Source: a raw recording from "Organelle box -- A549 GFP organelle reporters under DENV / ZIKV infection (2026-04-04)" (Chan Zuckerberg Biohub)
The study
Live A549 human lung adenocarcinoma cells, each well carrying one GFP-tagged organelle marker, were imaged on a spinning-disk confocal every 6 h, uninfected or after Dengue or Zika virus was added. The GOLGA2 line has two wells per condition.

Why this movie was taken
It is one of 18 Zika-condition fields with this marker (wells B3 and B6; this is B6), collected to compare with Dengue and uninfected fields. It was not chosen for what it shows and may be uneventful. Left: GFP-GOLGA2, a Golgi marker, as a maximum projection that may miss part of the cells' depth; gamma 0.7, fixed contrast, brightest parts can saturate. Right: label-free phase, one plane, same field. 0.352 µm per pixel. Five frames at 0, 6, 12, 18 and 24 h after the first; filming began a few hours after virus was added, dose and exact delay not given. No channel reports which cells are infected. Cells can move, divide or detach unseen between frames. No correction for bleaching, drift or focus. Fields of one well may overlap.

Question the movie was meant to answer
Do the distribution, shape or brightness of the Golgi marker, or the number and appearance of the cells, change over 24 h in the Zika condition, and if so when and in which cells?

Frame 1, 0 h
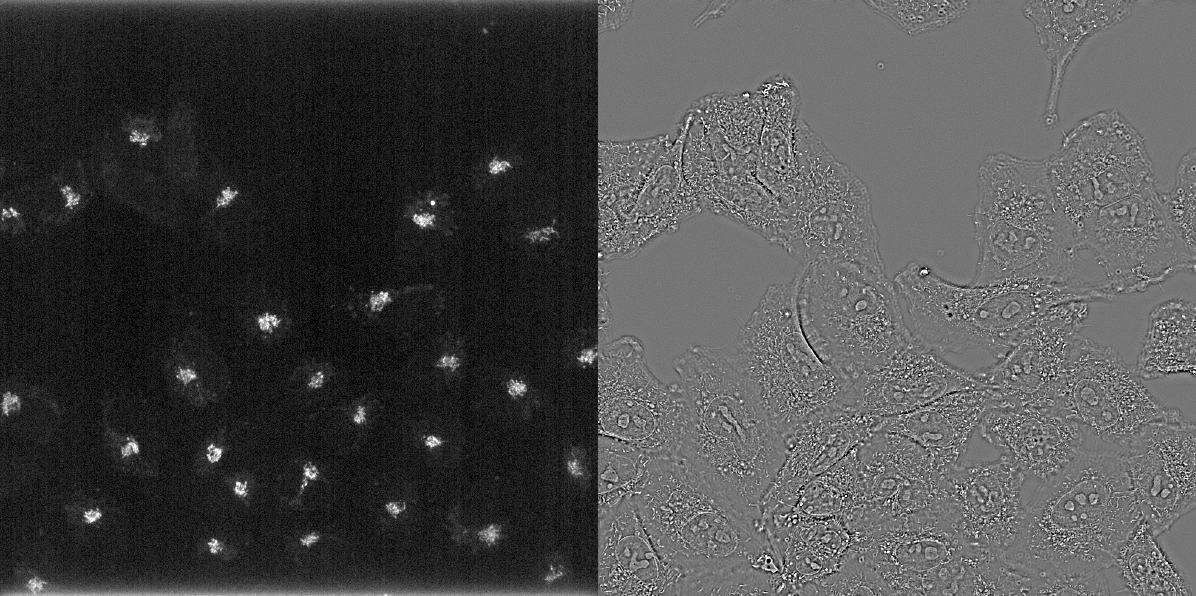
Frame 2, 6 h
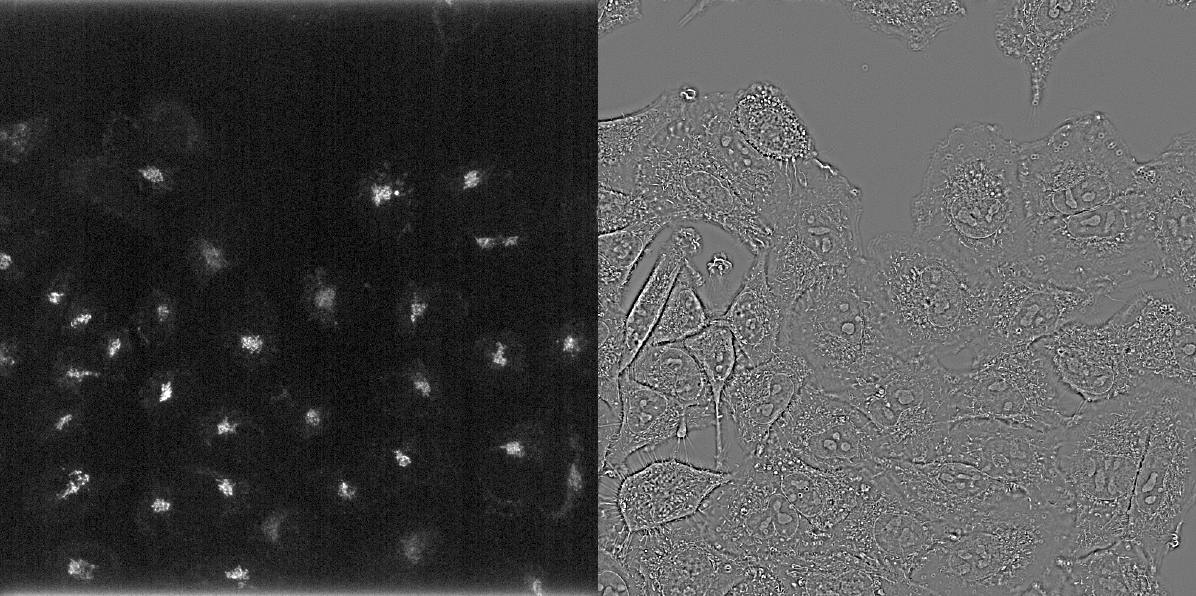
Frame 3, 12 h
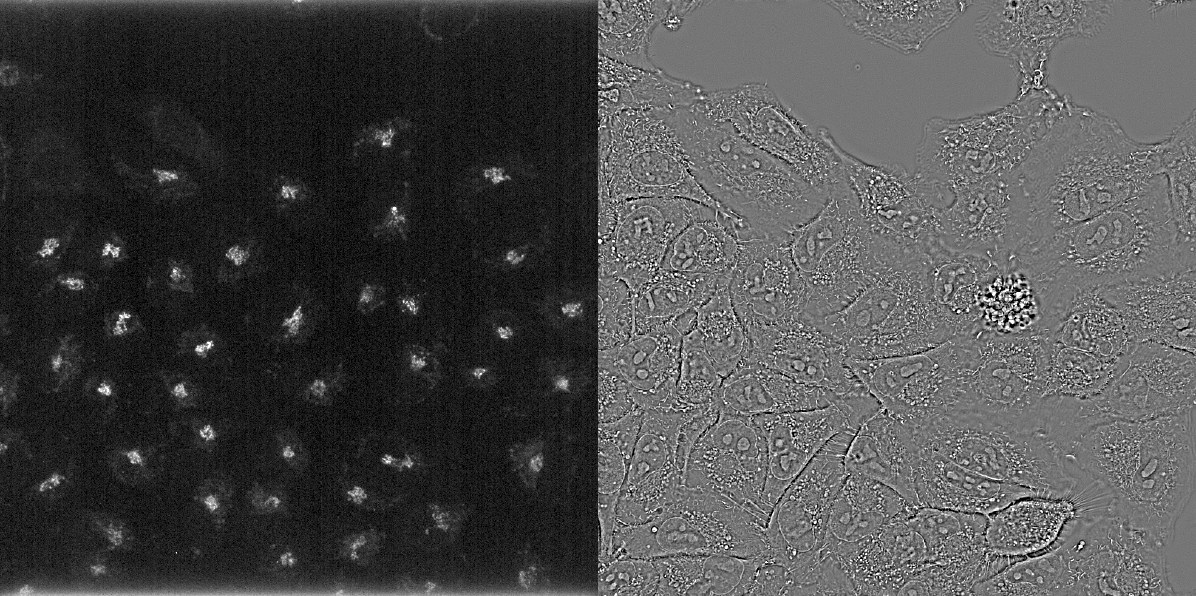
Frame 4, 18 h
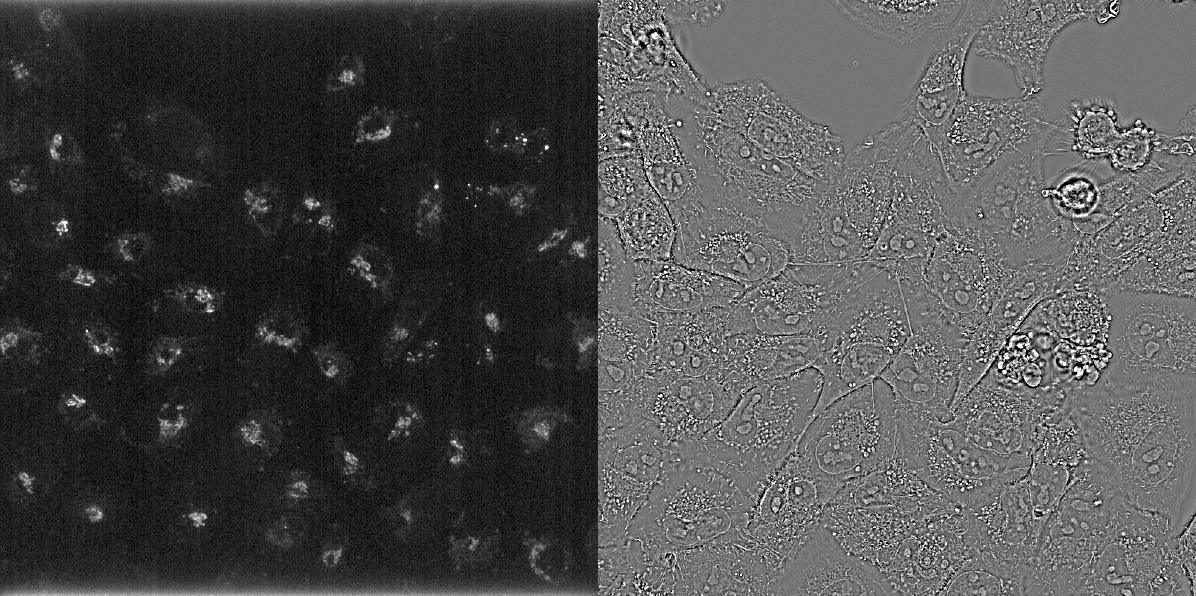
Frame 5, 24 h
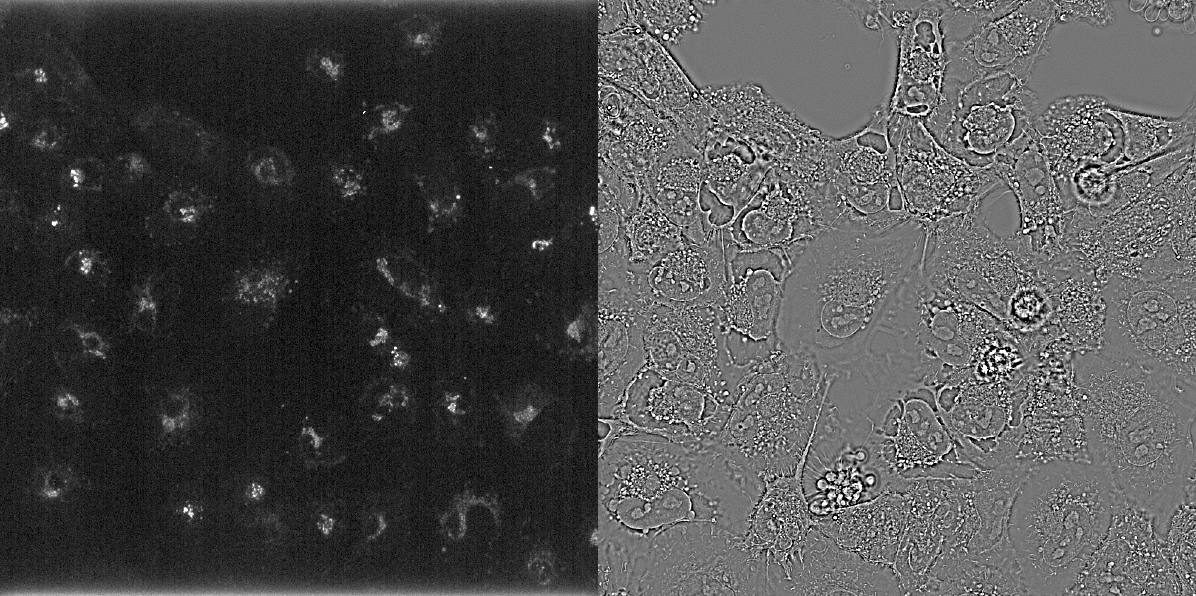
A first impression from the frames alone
Smooth clear spaces with thin continuous edges, some hugging the nucleus as crescents, appear within one interval. Seen: at 24 h many cells have granular cytoplasm and nucleus drawn into a sharp-edged body beside smooth, nearly granule-free areas. Several are closed by a thin outer edge. Such spaces are not evident at 18 h, and bare ground has not increased. Known: Zika causes ER-derived vacuolation in other cell types (PMC9555206). Inference: large vacuoles, retraction of granular cytoplasm within a still-spread thin lamella, or gaps between contracted cells would all fit. The second option would leave cell area unchanged and needs no vacuole.

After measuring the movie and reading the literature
Large clear compartments surround nuclei in final frame
In the last frame of one Zika-treated field, about 11 of roughly 42 lung cells show large, smooth, thin-walled clear spaces around a compact granular cell body; clear matches were seen in a dengue field but in neither of two uninfected fields, and swollen internal vacuoles are the likeliest but unproven explanation.

First, what is not settled. The tests that would show whether these spaces are inside cells (fluid-phase dextran, membrane dye, ER-lumen marker, z-stacks) cannot be run on this archive movie. The one texture test that seemed to rule out open gaps failed its control: at equal distance from strong edges, pockets, bare gaps and lamella overlap. GFP level did not separate them either.

What is seen is clear. At 24 h, about 11 cells, with 42 Golgi objects in the field as a rough denominator, have nucleus and granular cytoplasm gathered into one sharp-edged body beside smooth spaces closed by thin bright walls; some are crescents and some have septa. The 18 h frame shows ordinary spread cells, and one cell that stayed in place changed. Bare ground was 9.4 % then 9.3 %. Counts are by eye and unblinded.

Could processing have made it? The phase panel is one high-pass plane, so it exaggerates edges, sets broad areas to grey and hides what lies above or below. It can create dark fringes beside thick bodies, and cannot show whether a space spans the cell's depth. It is unlikely to create closed septa in some cells and not their neighbours in the same plane. The GFP projection plays no part in the finding.

Comparison is limited to five other fields. One dengue cell of about 53 holds a polygonal foam best read as vacuoles, and another has the same clear ring as the Zika cells. The other B6 Zika field has none (0 of about 39), and the B3 Zika field has 2-3 ambiguous narrow moats of about 47. Uninfected fields have 0 of about 47 and 0 of about 43, although one rounded uninfected cell has a narrow dark rim that resembles the B3 moats. So the form is clear in 1 of 3 Zika fields, 1 of 1 dengue fields and 0 of 2 uninfected fields: suggestive of infection, not proof, and not Zika-specific.

I infer merged intracellular vacuoles (about 50 %), by likeness to the dengue foam and by known Zika vacuolation. Retraction within a thin lamella (about 27 %) and clefts between contracted cells (about 20 %) remain open. Infection of these cells, membrane identity and mechanism are untested. The record has no paper. The nearest opened paper, PMC9555206, reports Zika-induced vacuoles in neural progenitors; the main primary report could not be opened. What would be new is only the moat shape in A549.

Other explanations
1. Granular cytoplasm retracted within a thin, still spread lamella, no vacuole (about 27 %). For: sharp-edged granular bodies and threads at outer edges; pocket texture is not distinguishable from lamella after matching. Against: septa and strongly bright closed walls are not seen around ordinary lamellae.
2. Fluid-filled gaps or clefts between or under contracted cells (about 20 %). For: several pockets sit at cell junctions and matched texture does not separate them from gaps. Against: bare ground unchanged (but that detector uses a 6-px smoothing and would miss small gaps), and several crescents appear to lie inside a continuous outer wall (crop c).
3. Focus or reconstruction artefact (about 3 %). Against: sharp nucleoli in both frames; neighbours without pockets in the same plane.
Crowding alone: both uninfected fields end with less bare ground (1.2 and 2.4 %) and no pockets.

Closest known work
Nearest opened: PMC9555206 (passages): Zika induces membrane-bound vacuoles in human neural progenitors by electron microscopy, and it describes an earlier report of massive vacuolization and paraptosis-like death in Zika-infected HeLa cells, fibroblasts and astrocytes. Same: vacuoles after Zika. Differs: cell type and method.
PMC7508361 (opened, passages): paraptosis-like vacuolization in Zika-infected human myoblasts. Differs: cell type.
PMC9431523 (opened, passages): Zika in A549; impedance falls from about 24 h with rounding; the passages returned mention no vacuoles. Same cell line.
PMC5470047 (Monel et al. 2017, EMBO J): could not be opened; title known from the reference list in a check. Whether it includes A549 or this crescent form was not checked.
PMC7697661 (not opened): abstract reports numerous vacuoles in Zika-infected neural progenitors.
Left as new, if the spaces are vacuoles: only the crescent or moat form in live A549 cells.

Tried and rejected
Texture as proof against gaps: rejected after the distance-matched control. That control gave no DENV value because the pockets there are too small for its segmentation, and covered at most 8 of 13 main pockets.
Automatic pocket detector: 4 hits in main frame 5 (3 pockets, 1 rounded dying cell); it missed most pockets, hit 1 object in main frame 3, 1 in uninfected B1 frame 4 (location not displayed; one dark round droplet is visible there), and one large object in dengue frame 2. Not used for frequency.
GFP level: pockets 30.1, bare ground 31.3, lamella 31.4; cannot tell lumen, lamella and gap apart. Some ROIs there touched walls.
Not opened: ZIKV_5, DENV_1, uninfected_7, uninfected2_5.

